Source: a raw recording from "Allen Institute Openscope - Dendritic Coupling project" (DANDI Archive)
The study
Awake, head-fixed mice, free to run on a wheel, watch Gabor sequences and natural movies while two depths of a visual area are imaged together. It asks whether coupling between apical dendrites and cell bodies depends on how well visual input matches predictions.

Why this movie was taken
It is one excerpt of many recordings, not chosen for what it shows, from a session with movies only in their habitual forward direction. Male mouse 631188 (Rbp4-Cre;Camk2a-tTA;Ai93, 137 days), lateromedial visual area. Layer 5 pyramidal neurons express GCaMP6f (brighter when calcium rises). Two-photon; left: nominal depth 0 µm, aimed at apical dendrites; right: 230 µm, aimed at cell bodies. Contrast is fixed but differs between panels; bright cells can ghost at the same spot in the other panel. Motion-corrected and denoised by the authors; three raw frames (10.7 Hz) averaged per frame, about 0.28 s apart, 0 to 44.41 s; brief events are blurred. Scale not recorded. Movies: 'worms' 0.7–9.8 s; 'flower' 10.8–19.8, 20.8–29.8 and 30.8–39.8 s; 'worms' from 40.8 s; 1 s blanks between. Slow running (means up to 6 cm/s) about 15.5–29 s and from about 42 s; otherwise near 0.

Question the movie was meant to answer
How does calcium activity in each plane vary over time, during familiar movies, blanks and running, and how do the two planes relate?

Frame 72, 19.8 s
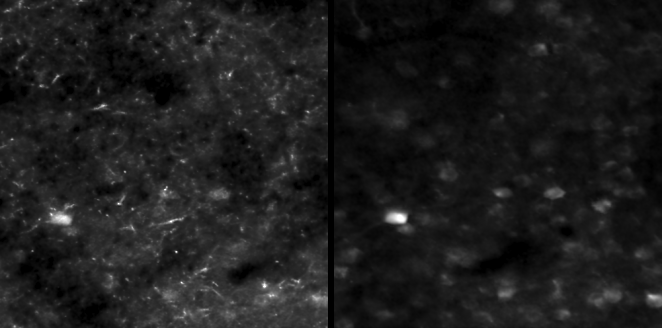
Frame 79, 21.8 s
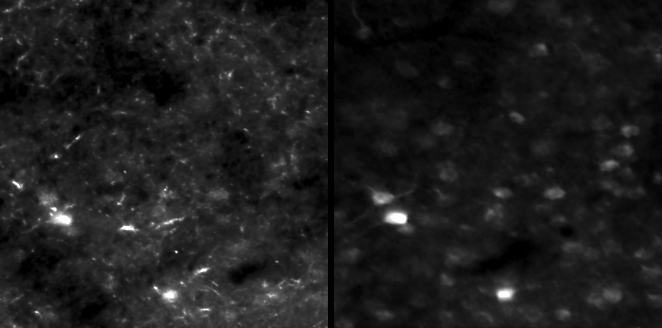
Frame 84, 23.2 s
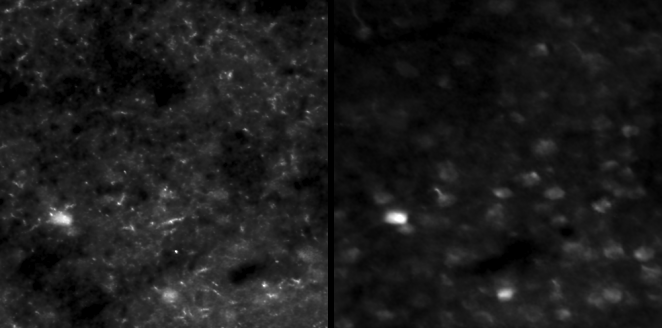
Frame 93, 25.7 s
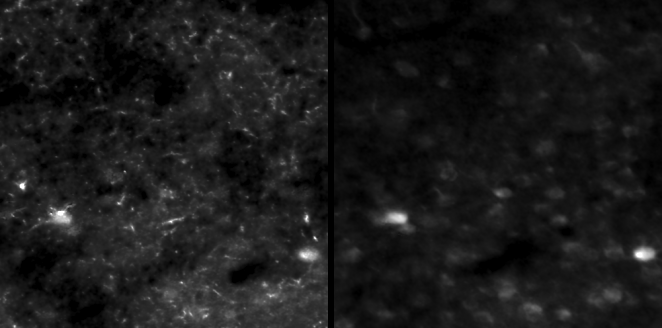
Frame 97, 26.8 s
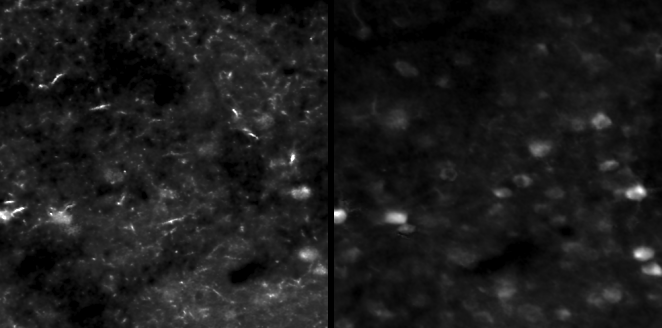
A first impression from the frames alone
The same small layer 5 group fires around the end of every 'flower' showing, with a probable weaker fifth member. Seen: the same four somata peak near 20.1, 30.2 and 40.2 s, each within about half a second of the screen going blank, and fall within about a second. A faint profile not listed in the notes also appears at its own fixed position at 20.1, 30.2 and 40.5 s. Showings one to three ended with running, as running stopped, and without running, and no such group appeared when 'worms' ended. Inference: this is a film-specific ending or offset ensemble. It could also reflect learned knowledge that the film is about to end, because the films are familiar and the edge cell once began before the blank.

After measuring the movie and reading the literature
Same few cells fire when one film ends
In one mouse, the same six deep cortical cells lit up around the moment each of three showings of one short film gave way to a blank screen, and not at the single ending of another film, most likely as an ordinary response to that film's last picture disappearing.

Missing tests first: without the stimulus frames, truncated endings or other repeats in the session, the cause of this activity cannot be established, and film-specificity rests on one comparison ending.

What is seen: when 'flower' ended and the screen went blank, the same six layer 5 cell bodies in lateromedial visual cortex became active in three of three showings. The first reader listed four and a probable fifth; the fifth is a real soma-sized body, and a sixth was missed. They rise about 1.4 to 7.6 times baseline and are otherwise nearly silent, apart from a second bump in two cells at 31.3 s and a few small events. At the one complete 'worms' ending none responded.

This is not chance selection. Of 89 candidates, six rise at every 'flower' ending, at most two at any other moment, and misaligned showings give at most one. Motion is at most 0.2 pixels. Running is not required, since the third ending came at rest; arousal was not measured. Averaging three frames and the authors' denoising could blur onsets by a few tenths of a second, and the excerpt limits the counts; neither would make the same six cells recur.

Timing favours, but does not prove, an offset response. Depending on whether frame times mark bin start, centre or end, median onset is about 0.28, 0.13 or 0 s after the film ends. A better yardstick is a cell in the same mouse, another field, that fires after four of four endings of three films: under the same convention it lags the six by only about 0.07 s. Against this, the edge cell led by up to half a second in one showing, and in another mouse four cells near both 'flower' endings start before the blank. I put a vanishing-image response at 65%, the last scene at 25% and learned expectation at 5%.

No matching group appears in the five other movies, none of which images these cells. The same mouse's single 'flower' ending in another field recruited an unremarkable 4 of 82 sites, so the claim covers only these six cells in this clip.

The record does not report this and no paper on the dataset was found. The nearest opened paper, the sister dataset in the same mouse line, describes mean offset transients; another reports V1 cells active about 300 ms after sequences give way to gray. What remains new is a single-cell, film-selective example: a new case of a known kind.

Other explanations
(1) Response to the last scene of 'flower', with visual and indicator delay: about 25%. For: 4 of 84 sites in another mouse begin before both 'flower' ends; edge lead in 1 of 3 repeats; other cells in this field lock to other moments of 'flower'; absolute timing unresolved. Against: onset close to that of an all-film offset cell.
(2) Learned expectation of the ending or film-identity memory: about 5%. For: habituated films; the edge lead and slight faint lead, both in repeat 1. Against: no comparable lead in the other 16 of 18 cell-repeats, and none in repeats 2 and 3. No manipulation tests it.
(3) Running or arousal: about 3%. Running: showing 3 ended at rest at full amplitude (record). Arousal (pupil) was not available; the clip's first 14 s are quiet overall, so the missing 'worms' response could partly reflect state.
(4) Artefact (motion, crosstalk, screen light): about 2%. Shifts at most 0.2 px and cell-shaped signals argue against. The left plane brightens diffusely by ~5-13 units around 'flower' ends and ~4 at the 'worms' end; neuropil and screen light are not separated there.

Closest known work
Nearest: PMC10192216 (opened, passages): same programme, genotype and indicator; ROI-mean dF/F shows transients at stimulus onset and offset to gray. Differs: Gabor and visual flow, population means, no named single cells, no films.
PMC10849505 (opened, passages): mouse V1 L2/3; a subpopulation is active ~300 ms after gray onset following a sequence; temporal structure in gray periods largely unchanged by training. Differs: gratings, L2/3, V1.
PMC8397750 (opened, passages): V1 neurons respond to repeated movies with sparse, temporally precise episodes; endings not addressed in the passages read.
PMC10619982 (opened, passages): movie-fields across visual areas and hippocampus; no ending group in the passages read.
PMC6974354 (abstract): L5 soma-tuft coupling. PMC11015011 (abstract): 'offsemble' means cells inactivated by a stimulus, a different thing.
Left as new: only a single-cell example, six LM layer 5 cells tied to one film's ending in one clip.

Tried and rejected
Running as cause (third ending at rest). Motion or focus jump. Crosstalk for the faint profile. Chance coincidence (shuffled repeats). Greater overall activity: rising counts at the 'flower' ends were the 97th/85th/85th percentile of windows, so it is the identity of the cells that repeats, not an exceptional amount of activity. General end-of-film response in this field (0 of 86 sites rose at the 'worms' end). A precise offset latency: withdrawn, because it moves by ~0.28 s with the time-stamp convention. Left-plane dendritic partners: the strong left blobs (>40 units) lie on the bright right somata (ghosts) except (55,221), beside a very bright cell; no pairing claimed. Matching ensembles elsewhere: none in five movies; at shifted control phases the main clip also yields up to 2 cells repeating in at least 3 of 4 film slots.

